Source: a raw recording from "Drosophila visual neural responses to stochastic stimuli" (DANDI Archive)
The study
The authors image neurons of the motion-detection circuit in the optic lobe of living fruit flies during visual stimulation. They alter ion channel expression in single cell types to ask how the timing of excitatory and inhibitory inputs affects the speed tuning of the direction-selective T4 and T5 cells. Mi1 cells are excitatory medulla inputs to T4.

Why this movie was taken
It is one of many recordings, from a female control fly with no manipulation listed (Mi1_GC6f), for comparison with flies whose Mi1 cells carry the sodium channel NaChBac or RNAi against the potassium channel slowpoke. Mi1 neurons express GCaMP6f (brighter when calcium rises), imaged by two-photon microscopy at 930 nm. One grey fluorescence panel; 195 frames, 0 to 59.69 s, about 0.31 s apart, each an average of 4 raw frames, so faster changes are blurred. Times assume 13 Hz; the series header says 3 Hz, taken to be an error. Lightly smoothed, fixed contrast, enlarged 2x; scale not recorded. Stored frames appear already motion-corrected, which can leave jumps or black margins. The stimulus during this excerpt is not stored; horizontal stripes or uniform flicker are probably stray stimulus light. The clip was not chosen for its content and may be uneventful.

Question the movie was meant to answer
How does calcium in unmanipulated Mi1 neurons vary over time during a visual stimulation session?

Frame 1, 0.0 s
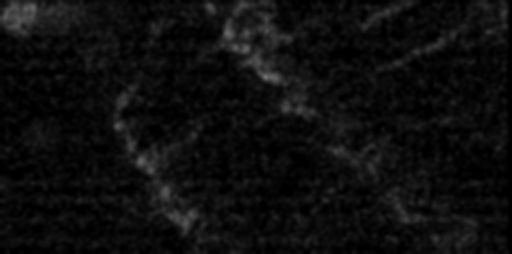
The cells here are Mi1 neurons, columnar interneurons of the fly medulla, repeated about once per visual column. From other work, each has a cell body in the medulla cortex and a neurite that descends through the layers, arborizing mainly in M1, M5 and M9/10. Their main input, L1, depolarizes and releases more glutamate when light falls, whereas Mi1 raises its calcium when light increases. That sign change needs inhibition: glutamate acting on GluClα and GABA acting on Rdl both contribute, and Mi1-type cells keep their ON responses when GluClα is lost from one cell type alone, so the sign is set across several synapses (PMC6845231). Mi1 is cholinergic and, with Tm3, makes most of the contacts onto T4 dendrites in M10 (PMC5435463). It thus supplies a fast ON signal whose timing relative to inhibitory inputs helps set T4 speed tuning. This control fly shows how Mi1 calcium behaves with its native channels, for comparison with NaChBac or slowpoke RNAi.

At the start, GCaMP6f reports low to modest calcium. The signal is mostly in two beaded bands of arbors, probably two medulla layers cut across neighbouring columns, with the beads likely terminals or varicosities. Thin straight processes beyond the central band are probably neurites, perhaps running toward the cortex, while the rounded patch in the corner could be a soma or out-of-plane neuropil. Uneven brightness among beads may reflect expression or focal depth as much as activity, so one frame cannot tell rest from response.

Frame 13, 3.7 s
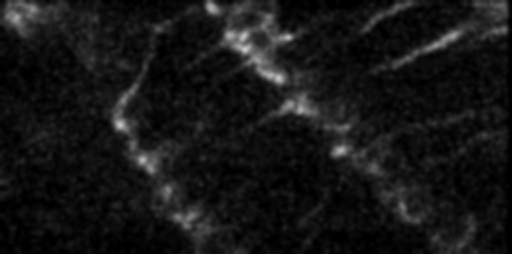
Mi1 cells in many columns now raise their calcium together, which points to a shared drive. From 2.8 to 3.7 s, GCaMP6f about doubles in the looped and elongated arbors, the bead pair and the outer neurite, and rises in the other band. The rise begins as the faint horizontal stripes in the dark space give way to an unsteady glow. If that glow is stray screen light, a steady screen has started to flicker, and each brightening would briefly relieve Mi1's inhibition, depolarize it and open calcium channels along the cell. The stray light itself changes far less than the arbors do, so it cannot account for their rise. Slight movement into focus could add to it, since the fine processes also look sharper.

Earlier, with the stripes still present, calcium is low and shows no lasting change. At 1.8 s the middle arbor of the central band, its process and the far beads of the other band brighten together for a single frame while the looped arbor barely changes. Brief movement of the brain through focus explains that better than one Mi1 seeing its own patch of light. Fine processes extending between the bands support reading them as two layers of the same columnar cells. The rounded corner patch rises too, somewhat less than the most responsive arbors.

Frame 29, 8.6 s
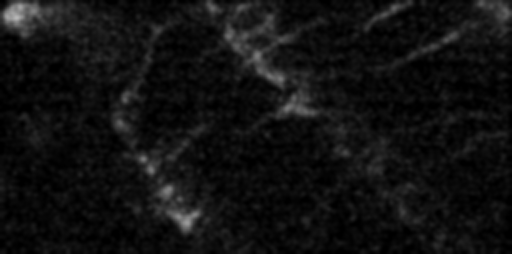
Mi1 calcium stays raised and fluctuates, generally climbing, for about four seconds before falling across most of the visible arbors. GCaMP6f is especially bright at 6.2 and 7.7 s in the central band, dips modestly between, and is much dimmer by 8.6 s. The dark space keeps brightening and darkening from frame to frame until 7.7 s, then settles into steady stripes by 8.3 s with nearly as much light on average. If this is stray screen light, Mi1 falls when the screen stops flickering rather than when it goes dark. Without repeated brightenings the cells would repolarize, calcium channels close, and pumps and buffers clear calcium; a fall to about a third of the response within 0.6 s is compatible with GCaMP6f decay.

The fall is unlikely to be purely calcium, however. At 8.6 s a bead in the central band almost disappears, while the far end of the other band stays bright with a changed outline and an oblique process beside it becomes clearer. Brain movement through the focal plane would explain such mixed changes, so the size of the drop is not a reliable measure of calcium.

The rounded corner patch brightens strongly at 7.7 s and the structure beyond the central band peaks at 8.0 s while the arbors fall, so movement probably brings both into focus, and the patch's identity stays open.

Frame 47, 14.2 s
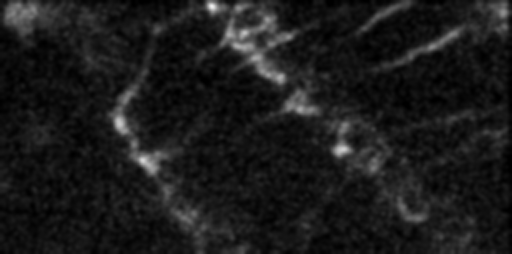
Mi1 calcium stays low for about four seconds, then rises again in many columns, so the cells can be driven repeatedly without a lasting shift in baseline. GCaMP6f in both arbor bands and the neurites is faintest at 12.3 s, then climbs through 13.2 to 14.2 s. Steady stripes fill the dark space during the low phase and give way to fluctuating light at 12.9 s, just before the rise. If this is stray screen light, Mi1 is quiet under a lit, unchanging screen and is driven when luminance begins to change. For an ON cell, calcium gained at each brightening would outweigh what is lost at each dimming, so flicker raises the average.

The looped and elongated arbors are the better evidence for calcium, because they stay dim through the low phase and then climb with their outlines kept. The triangular middle arbor is less reliable: at 10.8 s it flares, together with its process and the far beads of the other band, while the looped and elongated arbors do not, which points to movement through focus. The oblique process beside the other band also fades as that band brightens, and the lost bead in the central band returns, flickering at 11.4 s before its strong recovery at 13.2 s.

The rounded corner patch rises from its own low near 12.3 s but ends dimmer than at 8.6 s, so it partly follows the arbors and its identity remains open.

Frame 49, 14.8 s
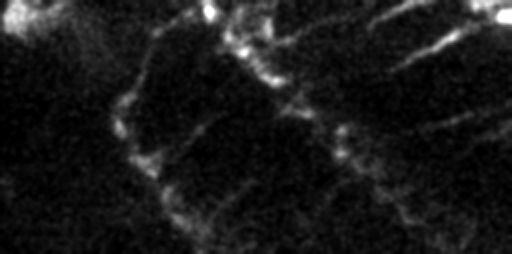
The fly's brain most likely shifts through the focal plane here, so Mi1 calcium cannot be read cleanly over this 0.6 s. A shared change in light drive should move both arbor bands together. Instead, the triangular arbor of the central band dims by almost a third and loses much of its apex by 14.5 s, and the curved process farther along fades, while arbors at the band's other end brighten into compact beads by 14.8 s. Local differences in light across columns could contribute, but would not readily explain altered outlines. Similar shifts, with the bright structure beyond the central band flaring as the triangular arbor weakens, came near 8.0, 10.2 and 12.6 s. That spacing of about 2.4 s, in both high and low calcium, suggests a recurrent body movement, perhaps a muscle contraction, rather than the stimulus.

The new plane does clarify the anatomy. Two fine processes now extend from the other band toward the central one, strengthening the view that columnar Mi1 neurites link two layers. Beyond the central band, a straight neurite leads toward a very bright structure that was faint at 14.2 s, possibly a soma or neurite bundle. The rounded corner patch doubles in brightness too, again consistent with movement.

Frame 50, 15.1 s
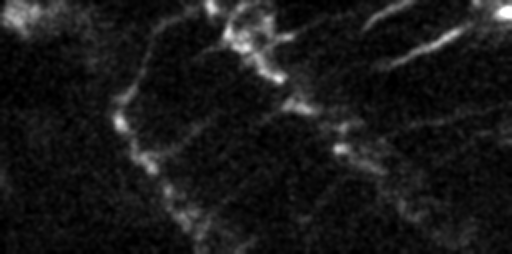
The fly's brain probably swings back toward its earlier focal plane, so the brightening of Mi1 over these 0.3 s is mainly recovery from the shift and gives no clear evidence of a new calcium response. The middle arbor of the central band regains most of what it lost, the bead pair and the upper beads of the other band brighten, and the looped and elongated arbors change by less than a tenth. The other band's curved process and the corner patch, which flared at 14.8 s, dim by about a third. Calcium in the drive still under way could add to this, but GCaMP6f rising or falling would not by itself redraw the arbors.

The new slice shows how the cells are built. A neurite from beyond the central band now runs into an arbor there, and fine processes leave the band's opposite side toward the other band, as expected if Mi1 neurites pass through one layer to reach the next. If the bands are M5 and M9/10, the very bright structure beyond could be M1 arbors, an alternative to my soma or bundle suggestion, though nothing here fixes which side is outer.

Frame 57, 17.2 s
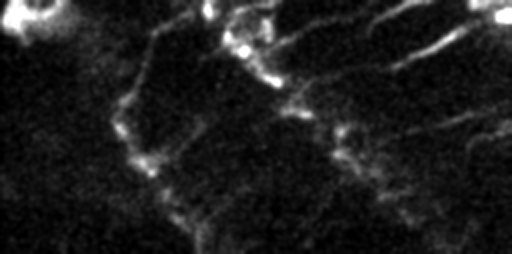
Mi1 calcium climbs slowly across many columns during these two seconds, so the drive that began near 13 s is still building the response. From 15.1 to 17.2 s GCaMP6f grows by roughly a fifth in the looped and elongated arbors and more in the middle beads of the other band, with frame-to-frame flicker on top. Repeated brightenings arriving faster than GCaMP6f can decay could sum in this way; the dark space keeps fluctuating, as expected if the screen is still flickering.

The abrupt change at 17.2 s is better explained by brain movement. The corner patch intensifies by over a third and the looped arbor condenses into bright spots, while beads in the next arbors change shape and the process running from the middle arbor toward the other band dims. It comes about 2.4 s after the shift at 14.8 s, in keeping with the earlier spacing.

The new slice shows a neurite from beyond the central band meeting the apex of the middle arbor, and another reaching the looped arbor, as expected if each columnar Mi1 axon feeds a local arbor. The dark area in the corner patch lies between a solid bright body and a curved process beside it, so it need not be a nucleus, and the patch could be a soma or neuropil.

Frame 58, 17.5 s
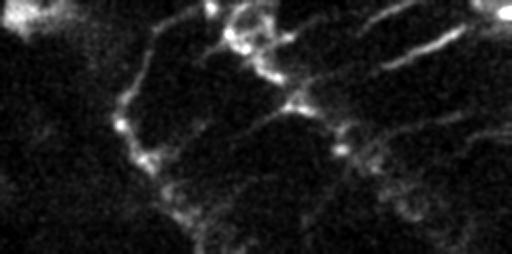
Mi1 reaches its highest signal of this phase as nearly every arbor brightens together, though part of the gain is the brain returning to its usual plane. Over 0.3 s GCaMP6f rises by about 5 to 15% in the looped and elongated arbors, the far end of the central band and most of the other band, and by about 30% in the middle arbor and the upper beads of the other band. A gain shared by both bands fits calcium still building under the continuing drive. Focus explains the rest: beyond the middle arbor, one bead of a pair fades while its partner becomes compact, and the process running from the middle arbor toward the other band, weak at 17.2 s, returns as the corner patch dims.

This slice catches the middle Mi1 arbor with a faint neurite entering its apex, two bright beads along its base and a process leaving the far side. That is what an axon passing through one layer on its way to another should look like. In Mi1, such continuity would let depolarization spread from its inputs to its outputs onto T4 in M10.

The corner patch loses its distinct dark area, so the soma reading remains unproven.

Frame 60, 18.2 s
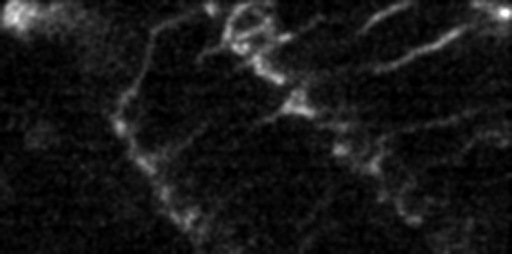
Mi1 calcium probably falls together across many columns here, the clearest shared change since the rise to 14.2 s. GCaMP6f dims stepwise through 17.8 and 18.2 s in the looped arbor, the beads of the other band and the thin neurites, while most of them keep their outlines. The fall starts as the fluctuating glow in the dark space turns back into steady stripes. If that glow is stray screen light, the screen has stopped flickering but stays lit, so Mi1 loses its repeated brightenings: it repolarizes, calcium channels close, and pumps and buffers clear calcium. Losing over a third of the signal in about 0.6 s fits GCaMP6f decay.

Focus still contributes, so the size of the fall is uncertain. The middle arbor loses less than a fifth and fills into a triangle, and farther along the band a long neurite now joins an arbor that sharpens as it dims slightly. That join repeats the pattern of an axon feeding a local arbor, in another column. The corner patch dims by about a quarter and shows no dark area, leaving its identity open.

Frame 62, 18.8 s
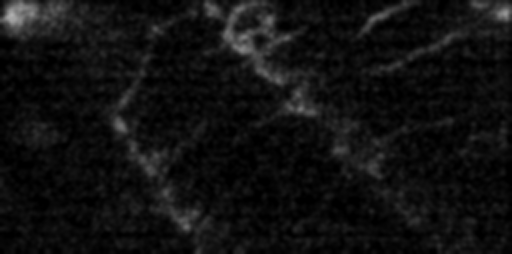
Mi1 calcium keeps falling across many columns, extending the shared decline that began by 17.8 s. GCaMP6f drops most between 18.2 and 18.5 s, then changes little in most arbors, as if calcium is approaching a low level. The drop spans both arbor bands and several neurites. Steady stripes remain in the dark space, so the screen is probably lit but unchanging; with no new brightenings, Mi1 would stay repolarized with calcium channels closed while pumps clear calcium. Losing most of the remaining signal within about 0.3 s is plausible for GCaMP6f decay.

The middle arbor, still bright at 18.2 s, now joins the fall while keeping its triangular outline, so its earlier brightness may have been a focus effect or a later response in its column. The rounded corner patch dims by about a quarter, less than the arbors but in the same direction.

Focus still shifts: the looped arbor's internal strands rearrange, the hooked arbor at the band's far end almost disappears, and the outer neurites dim unevenly. The depth of the fall therefore remains uncertain.

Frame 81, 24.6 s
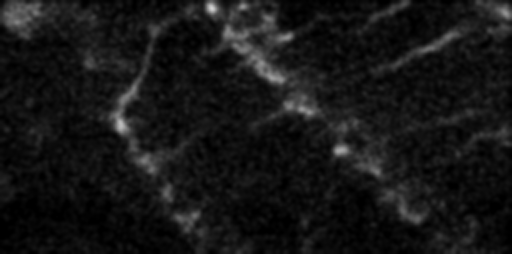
Mi1 cells stay at low calcium for about four more seconds, then rise together in many columns. GCaMP6f is weak in most arbors from 19.7 to 22.5 s, begins to climb near 23 s in the central band, the neurites beyond it and the nearer part of the other band, and stays raised at 24.6 s. The dark space shows steady stripes until 22.5 s and fluctuating light from 22.8 s. If this is stray screen light, renewed flicker, with each brightening relieving Mi1's inhibition, probably reopens calcium channels within about half a second.

Rises near 3, 13 and now 23 s, with falls near 8 and 18 s, suggest a stimulus that flickers for about five seconds and holds steady for about five. Since Mi1 is known to favour brightening, the fluctuating high phases may reflect repeated brightenings rather than one steady step.

The middle arbor, its process and the far beads of the other band brighten together at 20.9 to 21.5 s while the looped arbor does not, so focus is likelier than a local input. Movement also contributes later: the outer neurite peaks at 23.7 s just after the structure beyond the band flares, while a compact central-band bead and the other band's curved process are brightest at 24.6 s. The corner patch brightens at 20.3 to 20.6 s, out of step with the arbors.

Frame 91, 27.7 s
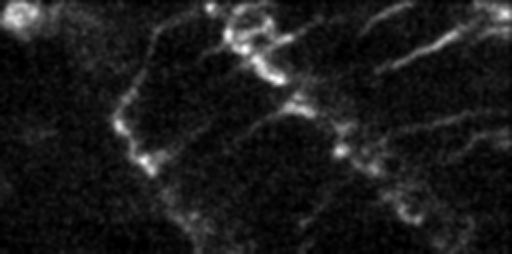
Mi1 calcium stays raised and climbs further in many columns, so the cells keep responding about four seconds after the rise began. After little net change to 26.2 s, GCaMP6f strengthens from 26.8 s in the looped, elongated and middle arbors of the central band and in the outer neurites. Repeated brightenings, each relieving L1's inhibition, could let calcium build up because GCaMP6f decays slowly, and the high phase still fits epochs of roughly five seconds.

Focus probably adds to the rise, since the looped arbor's strands sharpen. In the other band, one bead and its side process brighten by 26.8 s while the far end and the curved process dim by 27.7 s, so the response is not uniform.

At 26.8 s a neurite reaches a central-band arbor and a thin process continues beyond it on nearly the same line, the clearest sign yet of an axon passing through that layer. The corner patch brightens with the arbors this time and regains a rim with a mottled centre, which does not settle whether it is a soma or an arbor.

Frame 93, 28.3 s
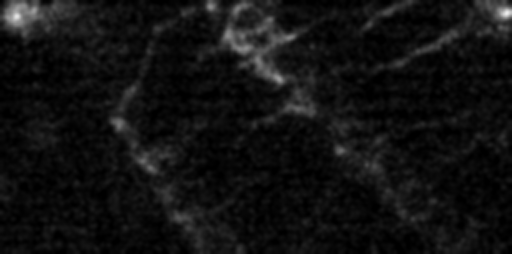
Mi1 calcium probably falls together across many columns, ending the high phase that began near 23 s. By 28.0 s GCaMP6f has slipped by under a tenth in the looped, elongated and middle arbors and by about a quarter in the other band and the bead pair; it then drops sharply by 28.3 s in both arbor bands and the neurites. The looped, elongated and middle arbors dim while largely keeping their outlines, so calcium loss is likelier than focus alone. Without further brightenings Mi1 would repolarize and its calcium channels close, though such a large drop within about 0.3 s is fast enough that movement may add to it.

Falls near 8, 18 and now 28 s strengthen the idea of alternating epochs of roughly five seconds, repeating about every ten. As at the earlier falls, the fluctuating glow in the dark space gives way to fine, steady stripes. If these are stray screen light, the screen remains lit, so Mi1 is losing changing light rather than light itself.

The bright structure beyond the central band dims by only about a tenth and the corner patch by a quarter, which argues against uniform signal loss. The patch's mottled centre fills in, so its identity remains open.

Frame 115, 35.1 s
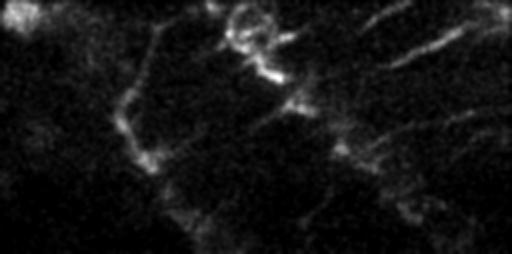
Mi1 cells hold low calcium for about four seconds, then rise together again, repeating the rises near 3, 13 and 23 s and strengthening the case for a stimulus cycle of about ten seconds. GCaMP6f is weak in most arbors from 29.5 s and faintest near 32.0 s. By 33.2 s both bands brighten, and by 35.1 s the looped and elongated arbors are strongest, probably as repeated brightenings let calcium build up.

The dark space holds a steady, finely striped glow throughout the low phase and begins to fluctuate at 32.9 s, sometimes brighter and sometimes darker than before. If this is stray screen light, a steady lit screen leaves Mi1 quiet and changing light drives the high phase.

Focus contributes. The middle arbor and the other band's far beads brighten together at 29.5 s, and again from 32.6 s alongside an outer neurite, slightly ahead of the looped arbor; this need not be an early local response. The far beads are then blurred by 35.1 s. The corner patch dims and recovers broadly with the arbors, suggesting it may contain responsive Mi1 tissue, but its peak near 34.5 s coincides with a flare of the bright structure, so movement shapes it too.

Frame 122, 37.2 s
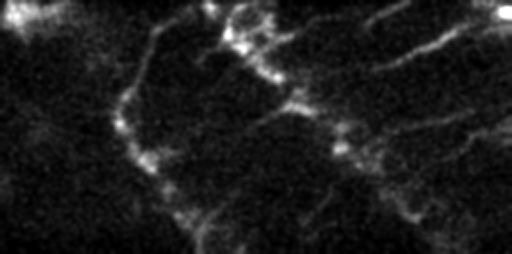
Mi1 calcium keeps climbing in most columns, so the drive that began near 33 s is still building the response. From 35.1 to 37.2 s GCaMP6f rises by about 25 to 30% in the looped and middle arbors and the beads of the other band, and by over half in the central-band bead pair; only the elongated arbor, already near its maximum, stays level. A slight dip at 35.4 s is too small to separate from flicker. The fluctuating glow in the dark space continues, and repeated brightenings summing under slow indicator decay could produce this ramp, as in the earlier high phases.

Brain movement best explains the sharper changes at 36.6 to 36.9 s. The very bright structure beyond the central band appears abruptly as the corner patch flares and the looped arbor's strands condense into beads, while upper beads of the other band dim, then recover by 37.2 s. The patch and bright structure also brightened together at 14.8 s, so focus weakens my argument that the patch belongs to responsive Mi1 cells.

This slice traces a neurite from beyond the central band into the looped arbor, and shows a forked process at the other band's far end, adding columns in which neurites plausibly link the layers.

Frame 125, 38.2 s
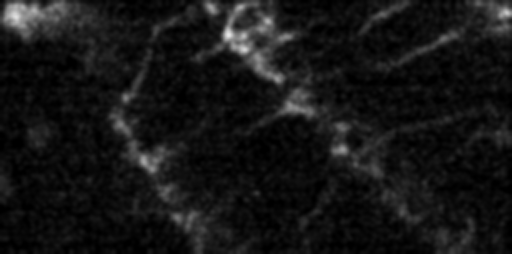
Mi1 calcium falls together across many columns, close to when a ten-second cycle predicts, after falls near 8, 18 and 28 s. GCaMP6f peaks at 37.5 s, weakens by 37.8 s in the elongated and middle arbors, then drops further by 38.2 s in both bands and most neurites. The looped, elongated and middle arbors keep their outlines, so falling calcium is the likeliest cause: Mi1 repolarizes, calcium channels close, and pumps clear calcium.

Fine stripes cross the dark space from 37.8 s, replacing the fluctuating glow, as at 28.3 s. If they are stray screen light, the fall again comes when the screen stops changing while staying lit. The cell would then lose the brightenings that drive it, and whatever response steady light evokes is too small to hold calcium up.

Focus still contributes: the middle arbor fills into a triangle while dimming, and a neurite's junction with the central band becomes clearer. The corner patch dims by about a fifth, less than the arbors.

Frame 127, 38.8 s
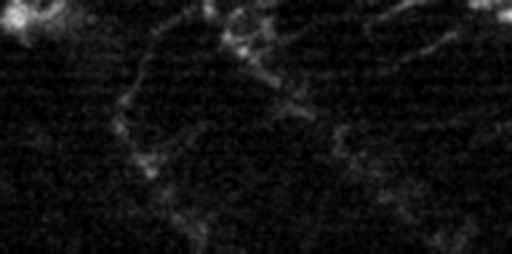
Mi1 calcium keeps falling across many columns, completing most of the shared drop that began by 37.8 s. GCaMP6f dims in both arbor bands and the neurites by 38.5 s, then further in the elongated and middle arbors and the neighbouring bead pair by 38.8 s. A decline over about a second fits closed calcium channels, continued clearance by pumps and slow unbinding from GCaMP6f, as in the earlier falls.

The bands do not fall equally. By 38.8 s the beads of the other band have lost about a third of their signal since 38.2 s, against about half in the central band, its curved process changes little, and the bright structure beyond the central band and the corner patch brighten again. Focus probably explains these differences, since the middle arbor also loses its filled triangle and its process. A side process from the other band, meanwhile, becomes clearer toward the central band, adding another likely interlayer link.

The corner patch shows lobes around a dark notch, still compatible with either a soma or an arbor.

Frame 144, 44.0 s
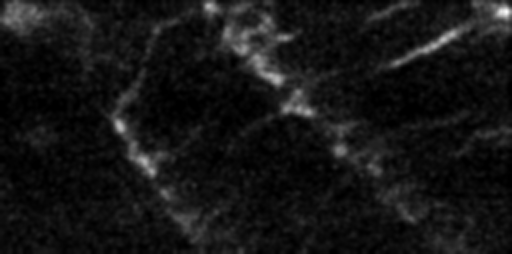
Mi1 cells stay at low calcium for about four seconds, then rise together for a fifth time, after rises near 3, 13, 23 and 33 s, so the roughly ten-second cycle holds without a clear lasting change in response. GCaMP6f is weak throughout and near its lowest from 40.6 to 41.8 s. The climb begins at 43.4 s, in the outer neurite and the elongated arbor first, and by 44.0 s both bands brighten strongly as calcium channels probably reopen.

Fine stripes in the dark space persist through the low phase and fade by 43.1 s, and from 43.4 s the glow fluctuates. If this is stray screen light, Mi1 is quiet under a lit, steady screen and responds within about half a second once the light begins to change.

Focus shifts continue in the low phase: the middle arbor and the other band's far beads flare together at 39.4 and 41.5 s, while the middle arbor's outline is broken at 41.2 s. By 44.0 s, a faint neurite reaches near its apex and a process leaves toward the other band, the fullest view yet of one axon linking layers. The corner patch stays dimmer than at 38.8 s.

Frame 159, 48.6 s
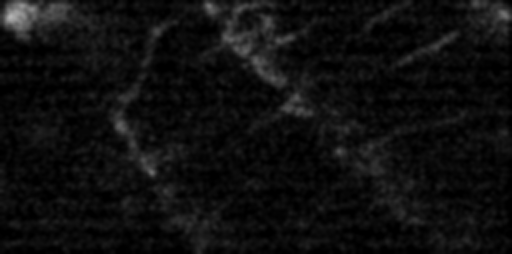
Mi1 cells sustain their fifth high-calcium phase for over four seconds, then drop together, on schedule after falls near 8, 18, 28 and 38 s. GCaMP6f sags in the central band from 45.2 to 45.8 s and rebuilds to a peak in the looped and elongated arbors by 48.0 s. By 48.6 s both bands and the outer neurites have lost more than half their signal. The looped, elongated and middle arbors keep their outlines through the drop, so it is mostly calcium: Mi1 probably repolarizes, calcium channels close and pumps clear the ion.

The mid-phase sag is less certain. At 45.2 to 45.5 s the looped arbor blurs while a neurite running into it, the bright structure beyond the band and the corner patch stand out, which points to focus, although weaker drive could contribute.

The fluctuating glow in the dark space gives way to strong, steady stripes as the cells fall. If this is stray screen light, it again favours a lit, unchanging screen leaving Mi1 quiet over darkness suppressing it. The corner patch dims by about a third between 48.0 and 48.6 s, less than the arbors but with them, so it may hold responsive Mi1 tissue that movement partly masks.

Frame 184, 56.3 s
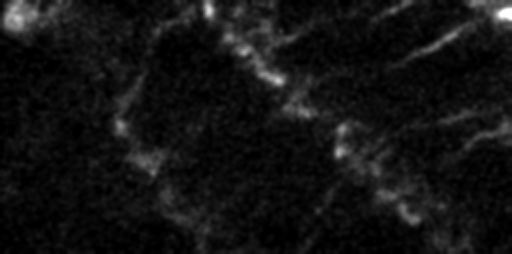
Mi1 cells stay at low calcium for about four seconds, then rise together for a sixth time, on the ten-second schedule but more weakly than before. GCaMP6f is faintest in most arbors at 52.3 s, starts to recover in the looped and elongated arbors and the bead pair at 53.2 s, and strengthens across the central band and outer neurites by 55.1 s. It then sags in the looped and middle arbors and is only partly restored at 56.3 s. At matching times in the fifth phase these arbors were about a third brighter or more. Depolarization probably reopens calcium channels as before; a weaker stimulus sequence, adaptation or a slightly different focal plane could each reduce the response. The far end of the central band is as bright as in earlier phases, which argues against simple exhaustion of all cells or bleaching.

The stripes persist through 52.3 s and give way to fluctuating light near 53 s, just as Mi1 rises. If this is stray screen light, Mi1 again responds to changing light and stays quiet under steady light.

Focus contributes: the other band's far beads and the middle arbor brighten together at 49.8 to 50.2 s, and the bright structure beyond the central band flares at 56.0 to 56.3 s with the corner patch. By 56.3 s a slender process leaves the central band farther along, probably another column's axon.

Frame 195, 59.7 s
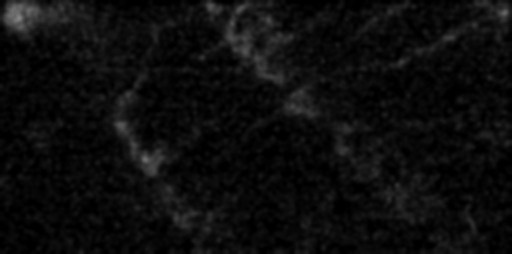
Mi1 cells end their sixth high-calcium phase together, on the roughly ten-second schedule. GCaMP6f peaks near 56.9 s in the looped and elongated arbors, a quarter to a third below most earlier peaks, drops at 57.5 s, rebounds in those two arbors at 58.2 s and falls in both bands at 58.5 s, fading further by 59.7 s. The rebound comes with a flare of the corner patch and of the structure beyond the central band, so movement probably adds to it. The elongated arbor keeps its outline through the final fall, as expected if calcium channels close and pumps clear the ion.

The fluctuating glow gives way to stripes by 58.5 s with the fall, again fitting a lit but unchanging screen that leaves Mi1 quiet. The central band's far end fades most while the other band stays visible, so focus or differences between layers or columns also contribute. The corner patch halves from its flare and remains unidentified.

At 57.8 s the middle arbor's process and a side process of the other band point at each other nearly in line, the best sign yet of one Mi1 axon linking two layers.

Across the minute, these unmanipulated Mi1 cells respond at every cycle. The first five responses are similar in size and the sixth is smaller in most arbors, though movement prevents precise amplitude comparisons.

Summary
Mi1 neurons are columnar ON cells that pass luminance signals from outer medulla to T4 dendrites. From other work, L1 releases less glutamate when light increases, and glutamatergic (GluClα) and GABAergic (Rdl) inhibition together give Mi1 its ON response (PMC6845231). Here GCaMP6f shows Mi1 arbors in two bands, probably medulla layers, linked by fine processes that probably belong to single axons.

Calcium starts low, then rises together across many columns from about 3, 13, 23, 33, 43.5 and 53 s. Each high phase lasts about five seconds; the first five mostly ramp up toward their end, and all finish in a shared fall near 8, 18, 28, 38, 48 and 58.5 s. Stray light in the dark space fluctuates strongly in every high phase and holds fine, steady stripes in every low phase, with nearly the same average level. The likely stimulus is therefore about five seconds of flicker alternating with five seconds of a steady, lit screen. Mi1 is quiet under steady light and driven by change, probably because repeated brightenings sum under slow GCaMP6f decay.

Brain movement, recurring about every 2.4 s in both phases, flares the corner patch and the structure beyond the central band, and explains most brief, local brightenings.

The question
Partly. Calcium in these unmanipulated Mi1 neurons roughly doubles or triples over its low level every ten seconds, in step across visible columns. The looped and elongated arbors show it best, because they change with each cycle while keeping their outlines. The first five responses are similar; the sixth is clearly smaller in most arbors but not at the central band's far end, so a weaker stimulus, adaptation and focus all remain possible.

This strong shared rise is not typical of every control. Three other control clips carry the same five-second alternation in stray light, yet their Mi1 signal, averaged over the arbors, hardly differs between flicker and steady periods or changes in mixed directions. One control cannot stand for the group, or show what NaChBac or slowpoke RNAi changes.

Focus shifts make amplitudes unreliable, averaging over 0.31 s hides the fast kinetics relevant to speed tuning, and without the stimulus record I cannot assign responses to individual brightenings.

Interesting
First, Mi1 calcium begins to rise within about half a second of the stray light starting to fluctuate and falls as it becomes steady, with little change in average light. Mi1 may respond to contrast and adapt to steady luminance. Confidence is high for the timing, moderate for the cause. Test: record screen luminance with a photodiode and present steady grey, darkness, flicker and single brightening steps separately.

Second, other control flies seem to see the same alternation without this shared rise. The part of the screen seen by the imaged columns, the flicker pattern or the state of the fly could differ. Confidence is low to moderate. Test: map each arbor's receptive field, then align responses to the stored stimulus across flies.

Third, the brain moves every two to three seconds regardless of the stimulus. Rhythmic muscle activity could cause this. Confidence is high for the movement, low for the source. Test: image volumes with a calcium-insensitive red marker while filming the proboscis and head.

